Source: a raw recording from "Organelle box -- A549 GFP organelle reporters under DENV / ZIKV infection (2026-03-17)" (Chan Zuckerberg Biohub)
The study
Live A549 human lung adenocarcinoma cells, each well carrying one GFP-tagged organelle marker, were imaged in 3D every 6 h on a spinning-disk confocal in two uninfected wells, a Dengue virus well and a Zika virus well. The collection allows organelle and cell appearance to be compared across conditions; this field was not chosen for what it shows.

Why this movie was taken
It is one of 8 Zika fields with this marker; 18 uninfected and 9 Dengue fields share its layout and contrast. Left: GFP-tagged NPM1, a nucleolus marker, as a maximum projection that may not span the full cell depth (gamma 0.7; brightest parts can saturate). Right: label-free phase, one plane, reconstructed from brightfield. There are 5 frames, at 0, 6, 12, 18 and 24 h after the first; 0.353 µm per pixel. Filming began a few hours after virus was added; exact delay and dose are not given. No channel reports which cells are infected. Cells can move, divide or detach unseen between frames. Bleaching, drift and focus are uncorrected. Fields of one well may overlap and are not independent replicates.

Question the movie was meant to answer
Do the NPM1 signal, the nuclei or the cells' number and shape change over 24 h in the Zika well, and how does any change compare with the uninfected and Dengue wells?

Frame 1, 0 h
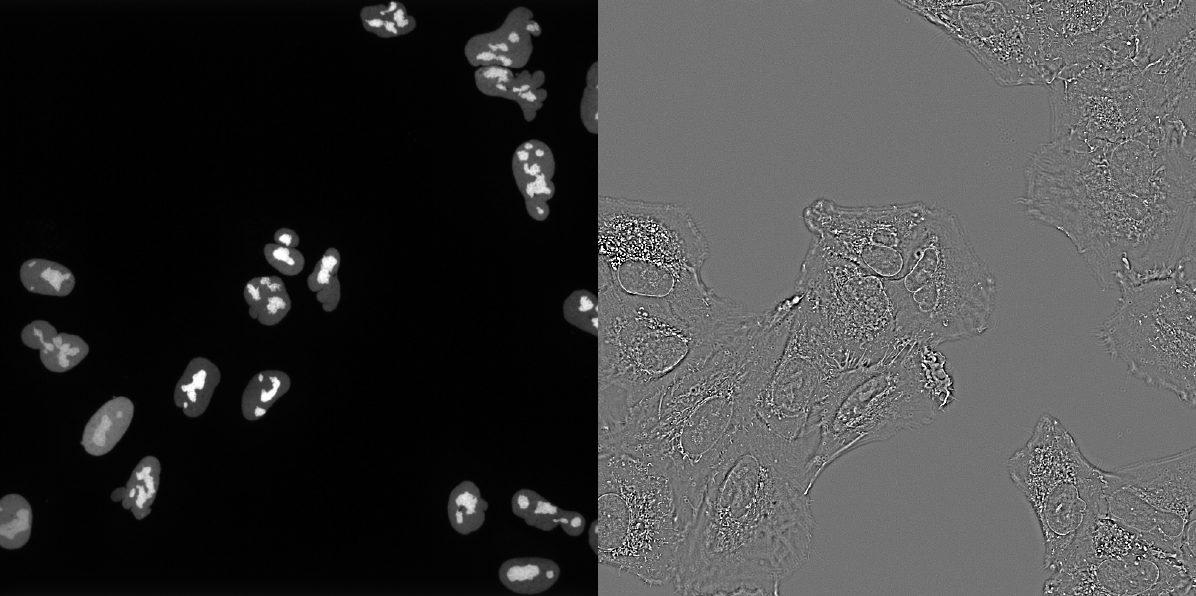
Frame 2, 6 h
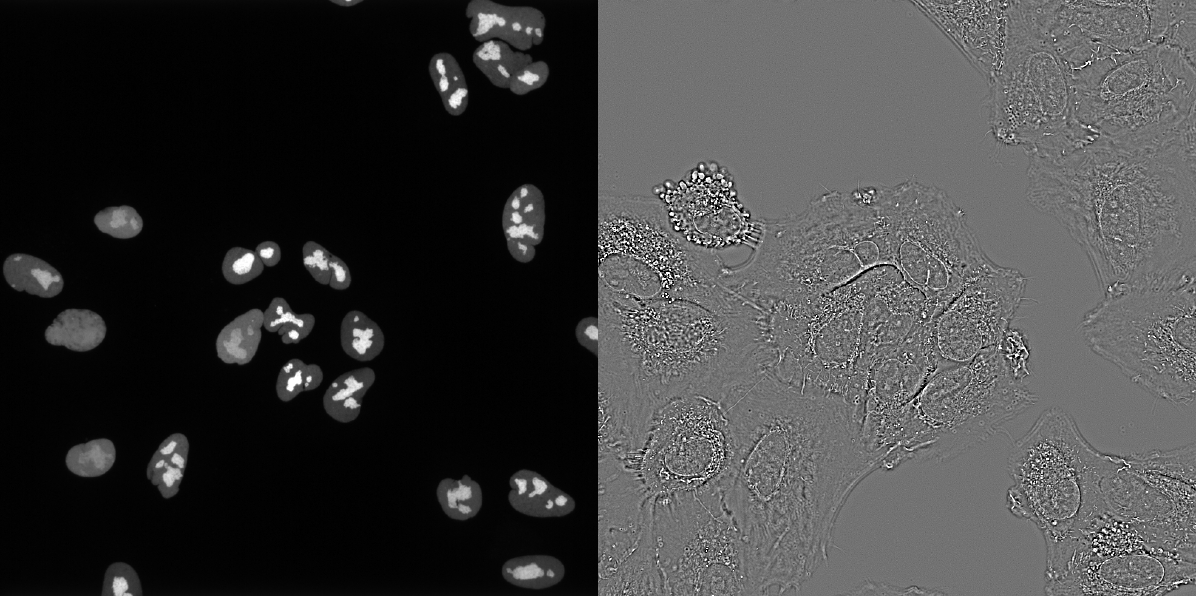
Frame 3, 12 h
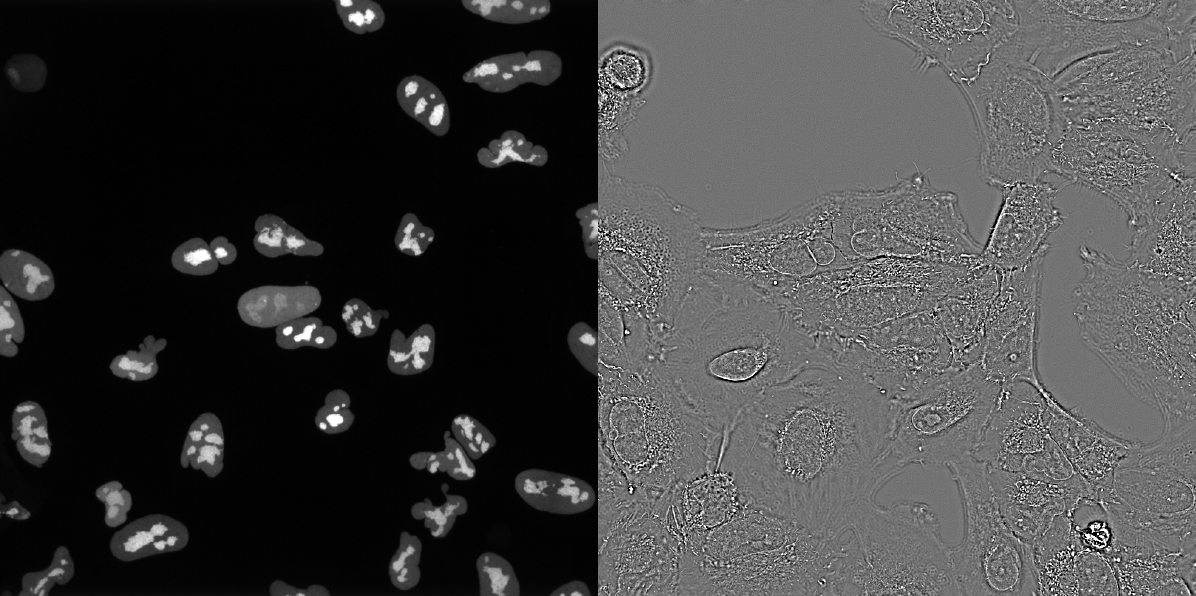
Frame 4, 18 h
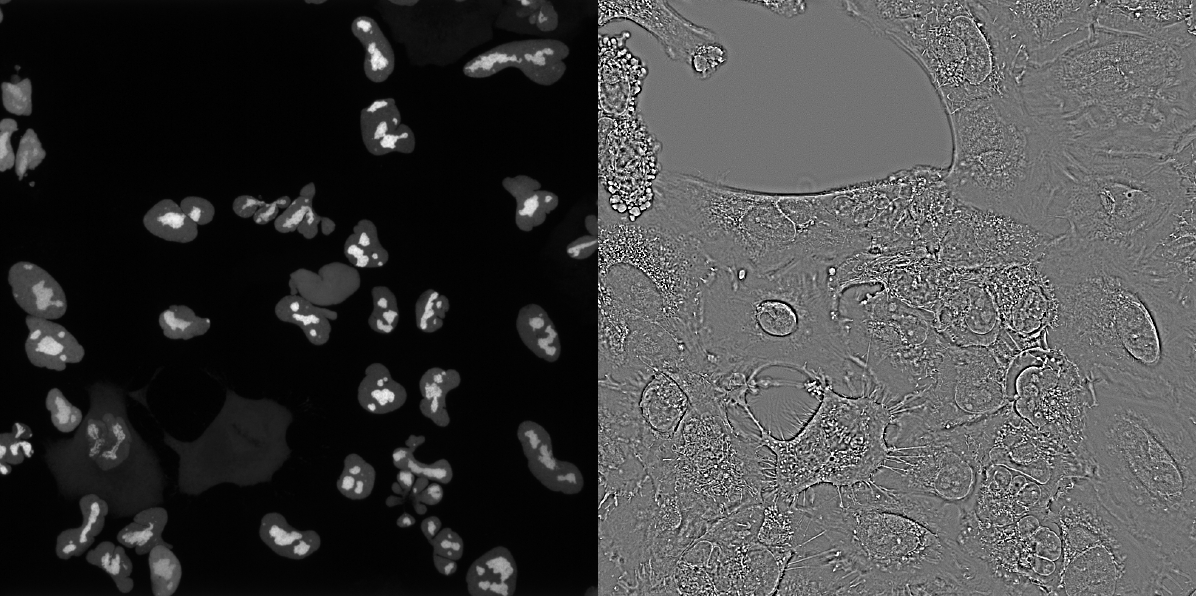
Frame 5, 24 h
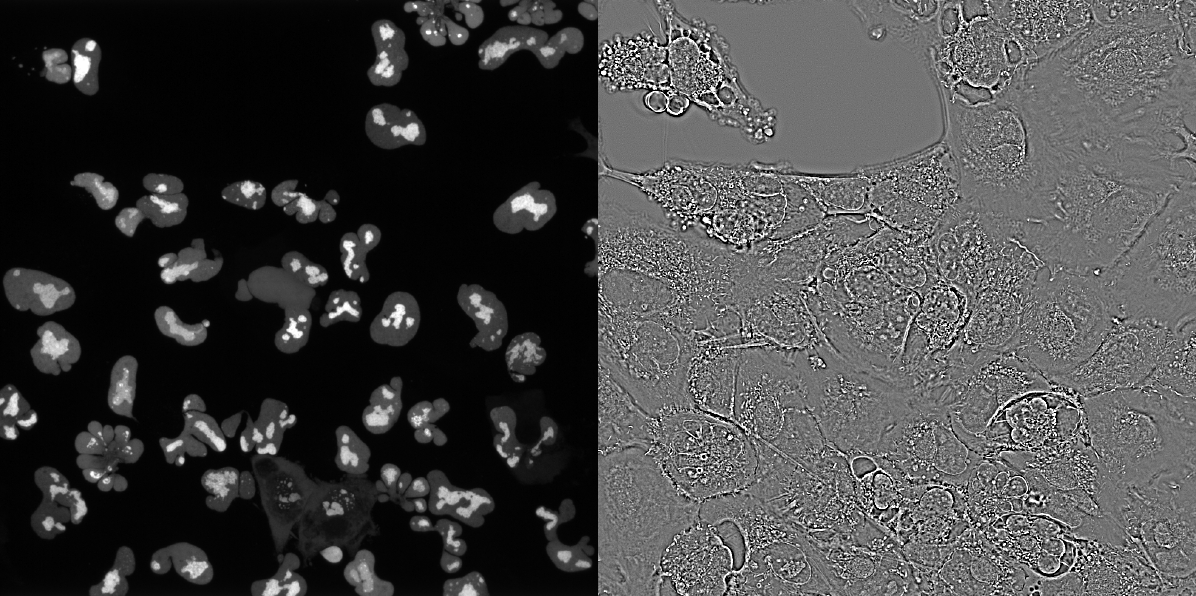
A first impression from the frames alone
Nuclei progressively bend around granular cytoplasmic masses while their nucleoli stay assembled. Frames: mostly oval nuclei at 0 h give way to crescents and lobes that cup granular, organelle-rich regions, yet NPM1 bodies inside them remain bright. Earlier scoring in the notes found more indented or lobed nuclei here than in the few uninfected and Dengue fields compared. Known: Zika compartments beside the nucleus can make it concave. Inference: a juxtanuclear force or a softened lamina reshapes the nucleus without general nucleolar stress. One well and unmarked infection limit the claim.

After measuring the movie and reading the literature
Nuclei become lobed in one Zika-well field
In one field of a Zika-exposed well, clearly lobed or dented nuclei rose from 3 of 12 to 22 of 29 in 24 hours, against 7 of 44 in two uninfected fields, while most kept bright nucleoli; two other Zika fields rose less (7 of 19), so a link to infection is plausible but unproven, and Zika is already known to dent nuclei.

What cannot be shown comes first. No channel marks infection, there is one Zika well, and this field was chosen for the finding. The fairer test, the two other Zika fields opened, gave 7 of 19 clearly deformed nuclei at 24 h against 7 of 44 in two uninfected fields, p=0.098. A link to infection is therefore plausible, not established.

Within this field the change is plain. Shuffled crops, touching nuclei removed, gave 3 of 12 clearly deformed nuclei at 0 h and 22 of 29 at 24 h. Automatic outlines rose from 14 to 72% irregular. I had seen the fields, so blinding was imperfect. The start was not simply oval: counting mild dents, 7 of 12 were already irregular, and by that looser class the other Zika fields show no excess (10 of 19 against 22 of 44). Single-field Dengue did not rise, 3 of 8 to 2 of 10.

Crowding alone is unlikely: an uninfected field at equal nuclear cover had 31% irregular outlines, and shape did not follow neighbour distance in the main field, although uninfected fields hint at such a trend. The GFP image is a maximum projection, which can stack or tilt nuclei into false lobes and fill real dents. Controls share it, but unseen overlap remains possible. A high threshold also blurred the ordering of the other fields.

Bending around granular masses holds for some cells only. One nucleus deepens its dent from 12 to 24 h and cups a rounded granular domain. Across deformed nuclei of the main field, texture in dents matched cytoplasm at equal distance, 8 of 19 above 1. A looser post hoc test was positive only when three Zika fields were pooled. Phase is one plane, so this absence is weak evidence.

Nucleoli mostly persist: NPM1 ratio 4.11 against 4.60 in uninfected cells, p=0.018, with similar area and number. Infected neural progenitors lose about 40%. Rosette nuclei with only small NPM1 bodies are exceptions. Near one rosette, 6 h earlier, lay cells with cytoplasmic NPM1, one with a plate-like band suggesting mitosis. Lineage was not followed, and an uninfected field also has a rosette.

The nearest paper reports that Zika's viroplasm typically makes the nucleus concave and bean-like by 24 h. What is left as new is a live A549 count with an NPM1 readout. Force and lamina softening are untested. Viral, ER and lamin staining, cell by cell in replicate wells, would decide.

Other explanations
1) Field-to-field or well-to-well variation, or general toxicity or stress: cannot be excluded with one Zika well; about 25%. The main field is the extreme of three Zika fields (22/29 v 5/12 and 2/7), and its perinuclear texture is higher (42.9 v 34.7).
2) Abnormal mitosis or nuclear-envelope rupture: at 18 h one flat cell with cytoplasmic NPM1 and a dark plate-like band, and a neighbour with cytoplasmic NPM1 around a lobed nucleus; at 24 h a rosette near that position; lineage not followed. Against it being Zika-specific: a rosette in an uninfected field (crop 93). Likely for some rosettes; about 20% as main cause of the excess (this may itself be virus-driven, so these figures overlap).
3) Crowding: un2_7 at the same cover has 0.31 irregular v 0.72; in the main field shape does not follow neighbour distance (rho 0.03, p=0.87), but in uninfected fields there is a weak trend (rho 0.32-0.36, p 0.07-0.12). Sole cause about 10%.
4) Segmentation, projection or overlap: a maximum projection can stack neighbouring nuclei into one lobed outline, show tilted nuclei as elongated, and hide or fill dents. It applies to every field, and by-eye exclusion of touching nuclei kept the effect, but undetected overlap in thicker, crowded cells is possible; about 5% as main cause.
5) Softened lamina: no lamin signal, untestable.

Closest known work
Nearest: PMC8699624 (passages opened). In Zika-infected cells the ER gathers into a juxtanuclear viroplasm, mature in 23% of infected cells at 12 h and 79% at 24 h, and 'the nucleus is typically distorted into a concave bean-like shape adjacent to the viroplasm'; Dengue appears slower. Same: virus, timing, concavity beside a compartment. Differs: the passages read concern fixed, immunostained cells (SNB19) and give no count of concave nuclei and no NPM1 readout. Left as new here: only a live A549 count of deformed nuclei and their NPM1 state, without infection marking.
PMC5709411 (passages opened): Zika lowers nucleolar NPM1 by about 40% in infected neural progenitors, nucleolar number unchanged. Here the fall is about 10% in A549, infection unmarked.
PMC13517270 (passages opened): NS3 alone makes a replication-compartment-like structure; no match for nuclear-shape terms.
PMC10754076 (passages opened): live imaging of perinuclear replication compartments; no nuclear-shape result in the passages read.
PMC10766649 (passages opened): SUN2 in Zika replication, A549 included; no nuclear-shape match.
PMC5180086 (not opened, search abstract only): title reports mitotic abnormalities in Zika-infected neural progenitors.

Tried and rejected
Crowding as sole cause: unlikely. Merged outlines: excluded by eye, effect kept. Thresholds: 30 and 45 agree; 60 breaks the ordering of the other fields and the 0 h baseline. Granularity in dents: no enrichment when distance-matched; a looser post hoc test positive only in pooled Zika fields. General nucleolar loss: not found, small ratio fall only. Milder deformation class: no excess in the other two Zika fields (10/19 v 22/44). Not run: remaining fields (opening limit), infection per cell (no marker), single-nucleus tracking beyond one cell, z-stacks (projection only).

